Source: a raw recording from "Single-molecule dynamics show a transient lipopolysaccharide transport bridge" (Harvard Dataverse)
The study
The authors label one subunit at a time (LptA, B, C, D or E) of the machine that carries LPS from the inner to the outer membrane, and film single molecules in bacteria (inferred to be live Escherichia coli) by TIRF, which lights only the side of each cell next to the coverslip.

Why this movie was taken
It is one of a set comparing labelled LptB, the inner-membrane complex's cytoplasmic ATPase, with and without arabinose induction of an LptC-LptA fusion protein. Here the file name says induced; arabinose concentration, tag and dye are unknown, and the labelled subunit is inferred from strain numbers. Yellow to white: LptB. Blue: cell bodies from one inverted phase-contrast still taken about 16 s earlier and repeated in every frame, so it cannot show change and may be offset. No stimulus is recorded during the movie. Shown: 150 frames, 0.10 s apart (0 to 15.2 s), from a 41 s recording; a spot-rich 30.7 µm crop, 0.080 µm per pixel, smoothed, background-subtracted, fixed contrast, no bleach or drift correction. Spots can vanish by bleaching, blinking or leaving the lit zone; some may be dye on the glass.

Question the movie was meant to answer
How do LptB molecules move when the LptC-LptA fusion is induced, compared with uninduced cells?

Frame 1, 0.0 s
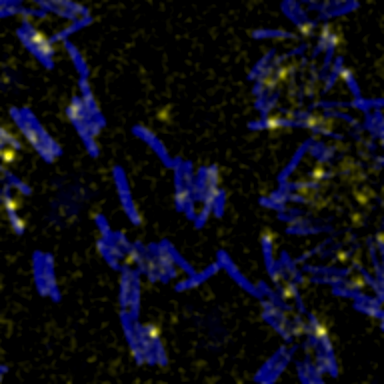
The Lpt machine carries LPS from the inner membrane to the outer membrane of these rod-shaped bacteria. From other work, an LptB dimer sits on the cytoplasmic face of the inner membrane beneath LptF and LptG, and its ATP hydrolysis drives LPS out of the bilayer and onto LptC. LptA extends the path across the periplasm to LptD-LptE in the outer membrane. LptB never touches that bridge, yet its motion can report on it: an unbridged complex should diffuse in the inner membrane, whereas one coupled to the far less mobile LptD-LptE should be held in place. The movie asks which behaviour LptB shows when the LptC-LptA fusion is induced. The fusion might favour bridging, or it might compete with or disturb normal assembly.

At the start, the visible LptB is sparse. Several cells, alone or in side-by-side clusters, carry one or two compact spots, while many have none, which probably reflects how few molecules are fluorescent rather than absence of LptB. Fainter haze over some cells could be fast-moving LptB smeared during exposure, out-of-focus molecules or autofluorescence. An isolated spot between cells is probably dye on the glass. A single frame cannot distinguish tethered from diffusing LptB; persistence at one site will be the test.

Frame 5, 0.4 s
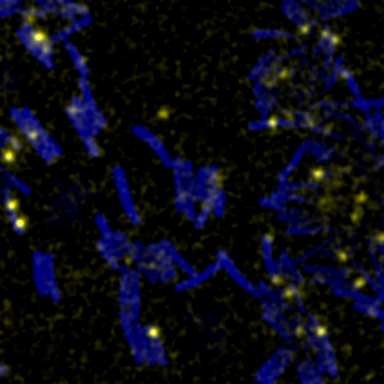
Much of the visible LptB behaves as if held in place over these 0.4 s. In the well-outlined cells, including the horizontal cell beside the crowded group and the clustered cells below, the bright molecules keep to nearly the same sites. From other work, a freely diffusing inner-membrane complex at roughly 0.1 µm²/s would typically wander about 0.4 µm in this time, which should be noticeable here. Coupling to LptD-LptE through a bridge could explain the confinement, but so could slow diffusion or crowding, and the spot outside the cells, probably dye on glass, is just as still.

Several molecules dim and recover at the same site, which suggests blinking or noise rather than departure. Others weaken without a clear path, including one at the far end of that horizontal cell, so bleaching, blinking and rapid movement remain possible. The shifting haze may include mobile LptB, but no individual molecule can be followed through it.

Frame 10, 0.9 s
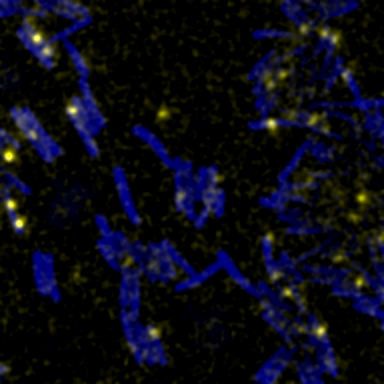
Much of the visible LptB still behaves as confined. The bright molecules in the horizontal cell, the paired sites in the small cell at the edge of the field, and one in the lower clustered cells have now kept their sites for 0.9 s, long enough for a complex diffusing at 0.1 µm²/s to wander about 0.6 µm. This strengthens the case against rapid free diffusion, but bridging remains only one explanation.

One molecule in the crowded group holds its position and brightness until 0.7 s, then is gone by 0.8 s with no visible path away. That abrupt loss fits bleaching or blinking of one or very few fluorophores better than gradual drift, though a fast release is possible. Conversely, LptB near one end of a paired cell, weakly visible at that site since the start, nearly doubles in brightness by 0.9 s. A second dye recovering beside a held one would do this, as would a mobile molecule pausing there. Signal has also returned at the far end of the horizontal cell, making permanent bleaching there less likely, unless another molecule arrived.

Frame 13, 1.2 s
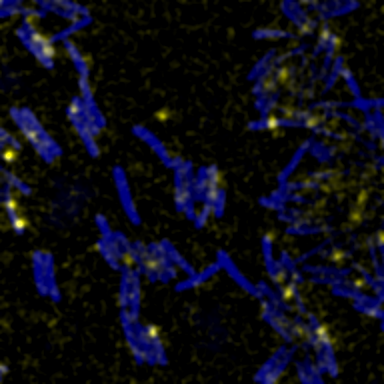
Two behaviours of LptB now stand apart. The bright molecules in the horizontal cell, the small edge cell and the lower clustered cells have held their sites for 1.2 s, so their confinement continues, still without showing whether a bridge causes it.

Elsewhere the signal is short-lived. The LptB near one end of the paired cell stays bright at 1.0 s, falls back to its starting level at 1.1 s and is part-way up again at 1.2 s, all within about 0.2 µm of one site. Blinking of one or two held molecules explains this, as would a brief pause there by a mobile one. In the central cluster, signal stretches along one cell at 1.0 s, then fades and partly returns. A membrane complex is too slow to cover that length in one exposure, so several molecules, or perhaps unassembled LptB moving through the cytoplasm, are likelier than one diffusing complex.

In the crowded region at the field edge, a compact molecule becomes faint and elongated by 1.1 s while a neighbour brightens. It may have begun moving, but overlapping, blinking molecules could look the same.

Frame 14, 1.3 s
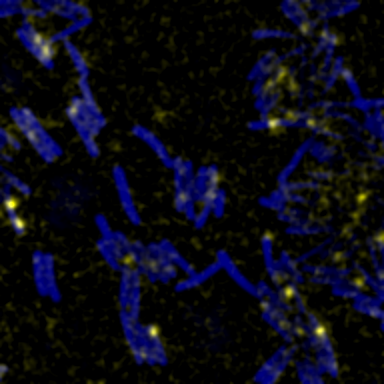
LptB's fluorescence is lost in single steps at some sites while other molecules stay held. The brightest change is a compact molecule at the edge of the field, just beyond the outlined end of a cell near the small edge cell: intense at 1.2 s, it is gone at 1.3 s with no comparable spot nearby. A complex diffusing at 0.1 µm²/s would typically move only about 0.2 µm in that interval, so bleaching or blinking is likelier than escape. Its position also leaves dye on the glass possible.

The isolated spot between cells, probably glass-bound dye, fades sharply too, showing that abrupt dimming need not involve Lpt release. One site in the central lower cluster also weakens without a visible path.

By contrast, both molecules in the small edge cell, the bright one in the horizontal cell and those in the lower clusters keep their sites, extending their confinement to 1.3 s. Disappearance therefore says little about bridge lifetime here.

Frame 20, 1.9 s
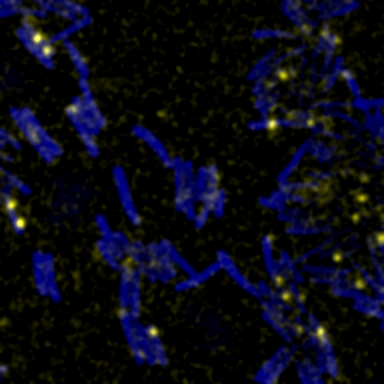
LptB now shows a possible relocation among the clustered cells below the crowded region. A bright molecule there holds its site until 1.5 s, then dims at 1.6 s and over the next 0.3 s settles roughly 0.3-0.4 µm from the original site. This could be slow movement of a loosely held complex, but loss of one fluorophore beside a dimmer neighbour would look the same. A second compact signal about 1.5 µm away in the same cluster sharpens at 1.6 s. LptB had been visible at that site from 0.1 to 1.1 s before fading, so this is probably a held molecule recovering from a dark state rather than a new arrival.

Elsewhere LptB remains confined. The molecules in the horizontal cell and small edge cell stay within about 0.2 µm of their sites over this interval. In the short cell near the chain, signal that had blurred by 1.3 s sharpens again into two compact sites by 1.9 s, the same two that were lit at 1.0 s, and neighbouring sites in the crowded region persist once they sharpen. Recovery of held, flickering molecules explains this better than mobile LptB docking afresh.

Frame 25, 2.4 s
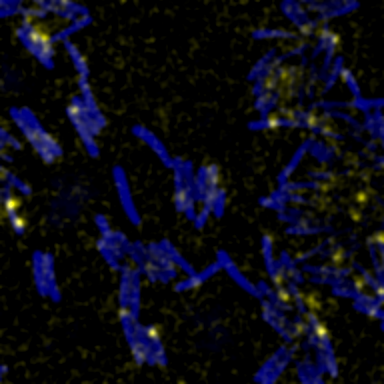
LptB in the short cell near the chain stays at its two sites, about 1.3 µm apart, while further signal lights up beside the upper one. From about 2.0 s the upper site is flanked by a second signal roughly 0.6 µm away, and at 2.4 s the two make a broad patch. The lower molecule dims from 2.1 s but remains detectable at its own site, so the new signal is unlikely to be that molecule on the move. A third labelled LptB recovering from a dark state, or arriving unseen, fits better. In the upper crowded group, a compact molecule dims and blurs at 2.4 s, too briefly to say whether it has moved.

The held molecules in the horizontal cell, small edge cell and lower clusters stay within roughly 0.2 µm of their sites. Over 2.4 s, a complex diffusing at 0.1 µm²/s would typically wander about 1 µm, so their effective mobility is probably at least tenfold lower. Several molecules in the right-hand crowded group also keep their places while flickering. A diffuse patch appears among the lower clustered cells at 2.4 s, possibly moving LptB.

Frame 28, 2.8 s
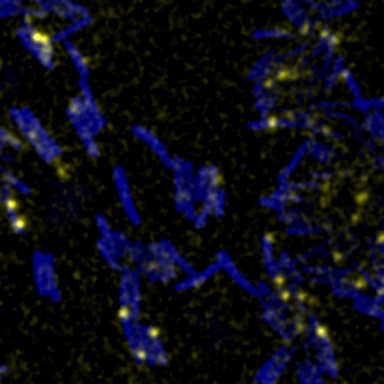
LptB in the lower stacked cells recurs at fixed sites. The molecule where the two stacks meet is weak at 2.4 s, then compact and brighter from 2.6 s, and a faint signal near the far pole sharpens the same way. Neither shows an approach path, so recovery from a dark state is likelier than docking, though a mobile LptB being captured would look similar. The molecule already held between them keeps its place and its brightness.

In the short cell near the chain, the upper patch is intense again at 2.6 s and stays elongated at its site, with a weaker signal still at the lower site. Held LptB overlapping a flickering neighbour fits this.

The diffuse patch among the crowded lower cells gives way to a compact signal about 1 µm away by 2.7-2.8 s, possibly a mobile LptB slowing. Brief signals beside the paired cells at 2.7 and 2.8 s lie outside their outlines, so they may be loose dye. The molecules in the horizontal cell and small edge cell remain confined.

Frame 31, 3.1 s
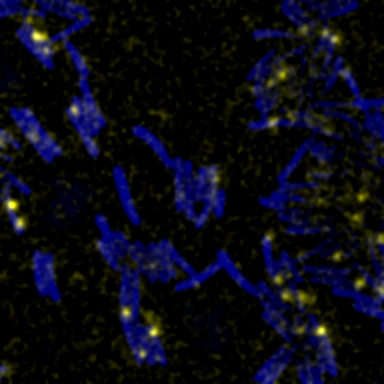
LptB in the short cell near the chain again shows two main sites about 1.3 µm apart. The upper one dims at 3.0 s and recovers by 3.1 s, while the lower one, faint at 3.0 s, is compact again at 3.1 s near its 1.9 s position. Slow molecules with flickering dyes explain this most simply, although a new arrival remains possible.

In the cell cluster hanging from the chain, LptB sharpens, blurs and sharpens again at one site, also consistent with a held molecule. Signal at that cluster's far pole is bright only at 2.9 s, too brief to classify.

The long-held molecule in the horizontal cell elongates at 3.0 s and is faint at 3.1 s. Loosened confinement, a dimming dye or overlap could each explain this; later frames must show whether it leaves. Both molecules in the small edge cell and those in the lower stacks remain within about 0.2 µm of their sites, extending the confinement to 3.1 s.

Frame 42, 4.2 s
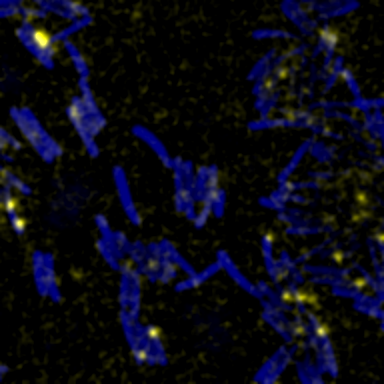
LptB held at one site can apparently vanish while its neighbours stay put. The long-held molecule in the horizontal cell does not recover after fading at 3.1 s, and no path leads away, so bleaching or a long dark state is likelier than bridge release. Where the two lower stacks meet, LptB dims at 3.8 s, brightens at 4.0 s and is gone at 4.2 s; the other two molecules there persist. Both in the small edge cell remain confined, stretching that confinement to 4.2 s.

In the short cell near the chain, the lower site is nearly dark from about 3.5 s while two signals sit about 0.6-0.7 µm apart around the upper site, merging into one intense patch by 4.2 s. The second of these was already beside the upper one before the lower site went dark, so the lower molecule probably bleached or blinked off rather than moving up. The second signal has shifted a few tenths of a micrometre along the cell since 3.0 s, as loosely held LptB might, although overlapping dyes could mimic that.

Among the crowded lower cells, diffuse signal stretches along a cell at 3.5 s, then gathers again near its start by 4.0 s, probably mobile LptB beside held molecules.

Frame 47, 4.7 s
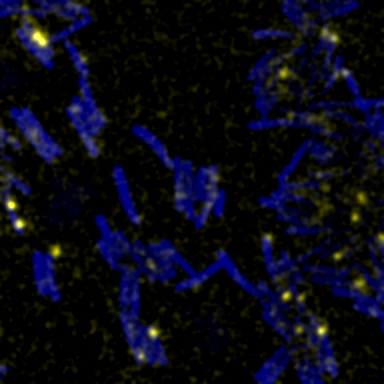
LptB in the crowded lower cells mostly behaves as held, and the mobile-looking part of its signal is short-lived. At 4.2 s two compact molecules about 1.2 µm apart lie beside a stretched tail. By 4.3 s the tail is gone and the second molecule is faint, but that site is compact again by 4.4 s and, like its steadier neighbour, remains through 4.7 s. A mobile LptB passing a flickering, held one would fit, as would overlapping dyes that blink. A brighter molecule farther down dims at 4.5 s and recovers in place, which again argues for blinking over release.

In the right-hand crowded group, a molecule that has kept its site since the start softens at 4.2 s and is compact again there from 4.3 s, so this is flicker of a held LptB rather than fresh capture. The intense patch in the short cell changes shape but not site. A molecule appears beside the paired cells' end only at 4.7 s, without an approach path and just outside the outline.

Both molecules in the small edge cell and two in the lower stacks remain confined.

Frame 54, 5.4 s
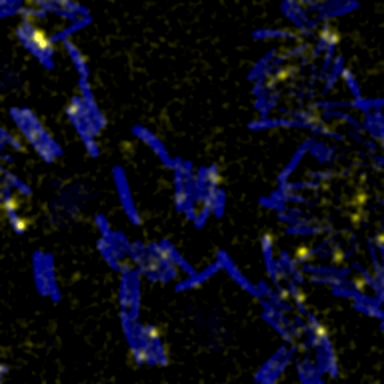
LptB in the small edge cell and lower stacks remains held through 5.4 s, by which time a complex diffusing at 0.1 µm²/s would typically have wandered about 1.5 µm. The inner molecule in the edge cell abruptly dims and broadens at 5.4 s, after staying compact until 5.3 s. That could be the start of release, but dye flicker is equally possible until later frames show whether it moves.

In the cluster hanging from the chain, LptB sharpens again by 4.8 s near the cell end and keeps that site, which supports a held molecule with a flickering dye. Among the crowded lower cells, a new compact molecule appears at 5.3 s and brightens in place by 5.4 s with no approach path, so dye recovery or capture could explain it.

The signal beside the paired cells is gone by 4.8 s, and another flashes between cells at 4.9 s, then recurs faintly there. Both probably come from dye outside the cells rather than working LptB.

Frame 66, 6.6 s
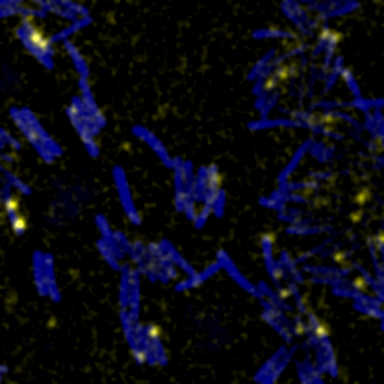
LptB in the small edge cell is still tethered or otherwise held: the inner molecule that dimmed at 5.4 s is compact again at 5.6 s and near its old site through 6.6 s, so that dimming was probably flicker rather than release. Two molecules in the lower stacks also keep their sites.

Among the crowded lower cells, LptB disappears without leaving. The molecule that lit up at 5.3 s weakens by 5.8 s, remains dimmer at 6.0 s and is gone by 6.1 s, without moving, after less than a second of visibility. LptB works as a dimer, so two labelled copies in one complex bleaching in turn could produce this, although the steps were not resolved and blinking could too. A second molecule there is compact at 6.2 s and gone by 6.4 s. The signal farther down is not clearly its relocation, because faint light was already there at 6.0 s.

Nearby, LptB sharpens again by 5.8 s about 1.4 µm from a held molecule. This site was lit repeatedly in the first four seconds, so a held, flickering LptB is likelier than a new arrival. Others dim and recover in place, as held molecules would.

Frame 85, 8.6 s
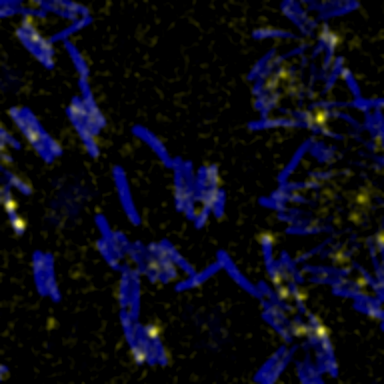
LptB in the small edge cell and lower stacks stays held: two molecules in each remain within about 0.2 µm of their sites through 8.6 s, when free diffusion at 0.1 µm²/s would typically have carried them nearly 2 µm. Something restrains these complexes for seconds, although a bridge remains only one candidate.

In the short cell near the chain, the intense LptB patch is lost. Two neighbouring signals persist to 6.9 s, mainly one is left at 7.0 s, and only weak signal remains from 7.1 s, with faint flickers at the old upper site by 8.4 s. This fits a few dyes bleaching or going dark in succession, but the residual signal could include LptB that began moving.

In the upper crowded group, weak LptB signal beyond the horizontal cell sharpens by 7.5 s, breaks up at 8.3 s, then becomes compact and bright at 8.6 s, roughly 0.5 µm from its 7.5 s position. That could be loosely held LptB shifting and pausing, or neighbouring molecules blinking in turn. LptB on the right flickers in place, as held molecules would.

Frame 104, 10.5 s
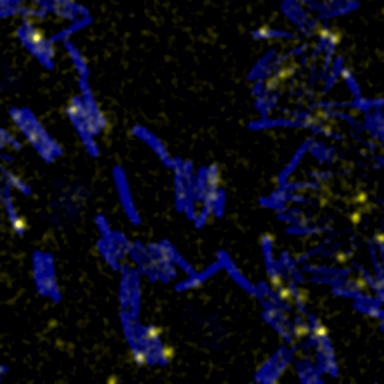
LptB held for seconds is again lost without visible travel. The inner molecule of the small edge cell, confined since the start, is still compact at 9.0 s but dark in a single step by 9.1 s and stays so through 10.5 s, while its partner stays put. Bleaching or a long dark state is likelier than bridge release, since no path leads away. Beyond the horizontal cell, LptB stays bright until 9.8 s and leaves only diffuse signal by 10.2 s, so dye loss and renewed movement both remain possible.

One LptB does seem to relocate. In a small upper cell a molecule lights up abruptly at 8.7 s, holds its site until 9.9 s, then shifts about 0.45 µm along the cell toward its nearer end by 10.4 s, passing through intermediate positions. A complex escaping brief restraint would do this. It dims in mid-shift at 10.0 s, however, so one dye fading as a neighbour lights up is also possible.

Other sites regain signal. In the right-hand crowded group, one LptB dims around 9.9-10.2 s and returns to the same site by 10.5 s. In the short cell near the chain, compact LptB returns at 8.7 s and is intense by 9.4 s, so permanent bleaching there cannot be the whole story. A third molecule appears at the lower stacks' edge by 9.6 s, by capture or dye recovery.

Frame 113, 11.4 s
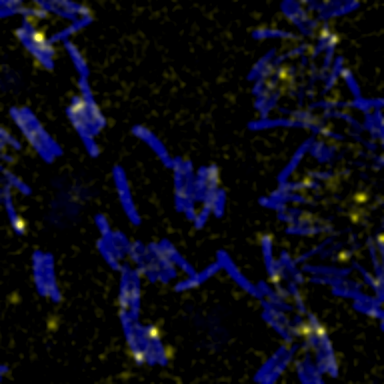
LptB in the crowded lower cells again goes dark without travelling. Of two neighbouring molecules about 1.4 µm apart, the lower is bright at 11.1 s, dimmer at 11.2 s and absent at 11.4 s, while the upper keeps its site. With no path away, bleaching or blinking is likelier than bridge release. Two other sites fade similarly: one at the right-hand crowded cells, steady since the start and dark from about 11.2 s, and the small upper cell's molecule, which stays near its new position until it fades at about 11.1 s. In the opposite sense, LptB becomes visible from 11.0 s near the edge of the right-hand group with no approach path, by capture or dye recovery.

Beside a steady molecule in the lower crowded cells, a broad LptB signal narrows by 11.2 s, its centre about 0.4 µm closer to that neighbour. Loosely held LptB could be settling, or one of several overlapping dyes may have dimmed. In the cluster hanging from the chain, the signal stretches at 11.4 s, too late to classify.

The remaining edge-cell molecule and two in the lower stacks stay confined, extending their restraint to 11.4 s, and the recent arrival at the stacks' edge flickers in place.

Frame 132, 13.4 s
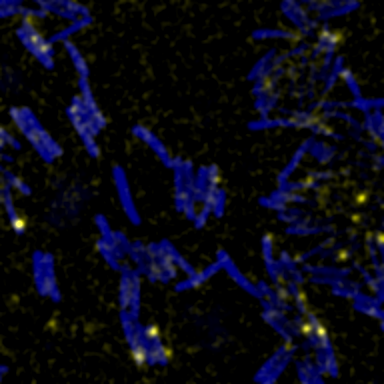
LptB in the short cell near the chain switches again between one bright signal and two weaker ones. It dims by 12.4 s, is intense near the same site at 12.8 s, and by 13.1 s is replaced by two signals about 1 µm apart that last to 13.4 s. Slow movement of LptB, or several nearby molecules blinking in turn, both fit.

In the lower crowded cells, the signal beside the steady molecule resolves into two LptB sites about 0.6 µm apart, both lit at 11.7-12.5 s. The outer one, occupied since the start, goes dark at 12.6 s and the inner one stays. Two molecules, one of them bleaching or blinking off, therefore explain the earlier approach better than one complex hopping. In the upper crowded group, a molecule held since the start is likewise lost in place at about 13.1 s.

In the right-hand crowded group, two LptB molecules blur around 12.0 s, then return compact to their old sites by 13.1 s; other spots soften at the same moment, so focus may contribute. Their neighbour near the group's edge alternates between compact and diffuse. The third site at the lower stacks' edge disappears around 12.4-13.1 s and recurs by 13.4 s, favouring a held, blinking molecule. The remaining edge-cell molecule and two in the lower stacks keep their sites.

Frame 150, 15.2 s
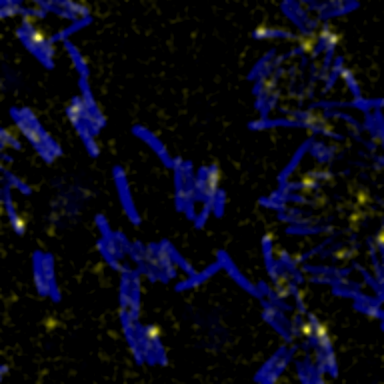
LptB held for many seconds in the lower stacks finally goes dark without travelling: the molecule near the far pole, compact since about 2.7 s, stays within about 0.3 µm of its site through 14.8 s and is absent from 14.9 s, while its partner, present since the start, remains. The flickering third site there is dark only in the final frame, too briefly to call a loss. With no path away, bleaching or blinking is again likelier than bridge release. The edge-cell molecule and the close pair in the lower crowded cells keep their sites.

In the small upper cell whose LptB seemed to shift at about 10 s, a molecule becomes visible again at 14.1 s nearer the cell end, about 0.3 µm beyond the last position, and stays there. It could be the same LptB recovering from a dark state or a different one. The short cell's LptB alternates between one and two signals, ending compact; blinking neighbours now seem likelier than sustained travel.

Over 15.2 s, the trackable LptB is mostly confined, with any mobile fraction poorly resolved. Whether the fusion strengthens or weakens that restraint requires the uninduced cells, and the tether itself is not visible.

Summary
The Lpt machine carries LPS to the outer membrane. The cytoplasmic LptB dimer powers extraction from the inner membrane and hand-over to LptC (PMC6744409); LptA then links it to LptD-LptE, whose low mobility should hold a bridged complex. There is precedent for such coupling: inner-membrane TolA, normally free to diffuse, becomes highly restricted when a colicin bridges it to outer-membrane proteins (PMC5852019). Here most trackable LptB was confined. About eleven sites, including the outer molecule of the small edge cell, one in the lower stacks and the brightest of the lower crowded cells, were occupied from 0 to 15.2 s with a scatter of only 0.04-0.09 µm. Others were lost in place, usually abruptly: the horizontal cell's molecule at about 3.1 s, the edge cell's inner one at 9.1 s, one in the upper crowded group at about 13.1 s and the lower stacks' far-pole one at 14.9 s. With no path away, bleaching or blinking is likelier than release. Other sites flickered and recovered in place. Brief smears, such as that at 3.5-4.2 s in the crowded lower cells, may be mobile LptB. The clearest candidate for movement is in a small upper cell, where LptB shifted about 0.45 µm along the cell around 10 s.

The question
Partly for induced cells; only a hint for the comparison. With the fusion presumably induced, the LptB that could be followed was mostly held, far longer than expected for free diffusion. Being held does not require the fusion, however: uninduced fields of the same dataset also contain several LptB sites fixed for the whole 15 s. What differs is the moving share. About 5% of tracks here shifted more than 0.25 µm in 0.4 s, against 15-26% in three other induced fields and 34-37% in two uninduced ones; stricter spot cut-offs lowered most values but kept the induced fields below the uninduced. This points toward more restraint with the fusion, but it rests on few, spot-rich fields of unequal density, and fast LptB blurs into haze. Some still spots could be dye on glass. Bridge lifetime stays unknown, and nothing here shows that a bridge is the tether: TonB, another inner-membrane protein, is also confined, to a region about 0.27 µm in radius (PMC5147803).

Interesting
1. Several lasting LptB sites lie at or near cell ends, including the edge cell's outer molecule and one at the tip of an upright cell above the lower crowded group. Poles might retain Lpt complexes or aggregates. Confidence is low: the sample is small and outlines may be offset. Test by mapping many molecules along cells with a simultaneous membrane stain.

2. Signal keeps returning at or near one site in the short cell (4.2, 9.9, 12.8, 15.2 s). Several LptB copies might cluster there; blinking of few dyes is equally plausible. Confidence is moderate for recurrence, low for clustering. Test with bleaching-step counts and dye-only controls.

3. In the small upper cell, LptB pauses for about 1.2 s and then moves toward the cell end (9.9-10.4 s), as a briefly tethered complex might. By contrast, LptB that seemed to approach a neighbour in the lower crowded cells was two molecules about 0.6 µm apart, both lit at 11.7-12.5 s before one went dark. Confidence in the upper-cell shift as movement is moderate, in tethering low. Test with two-colour tracking of LptB and LptD.

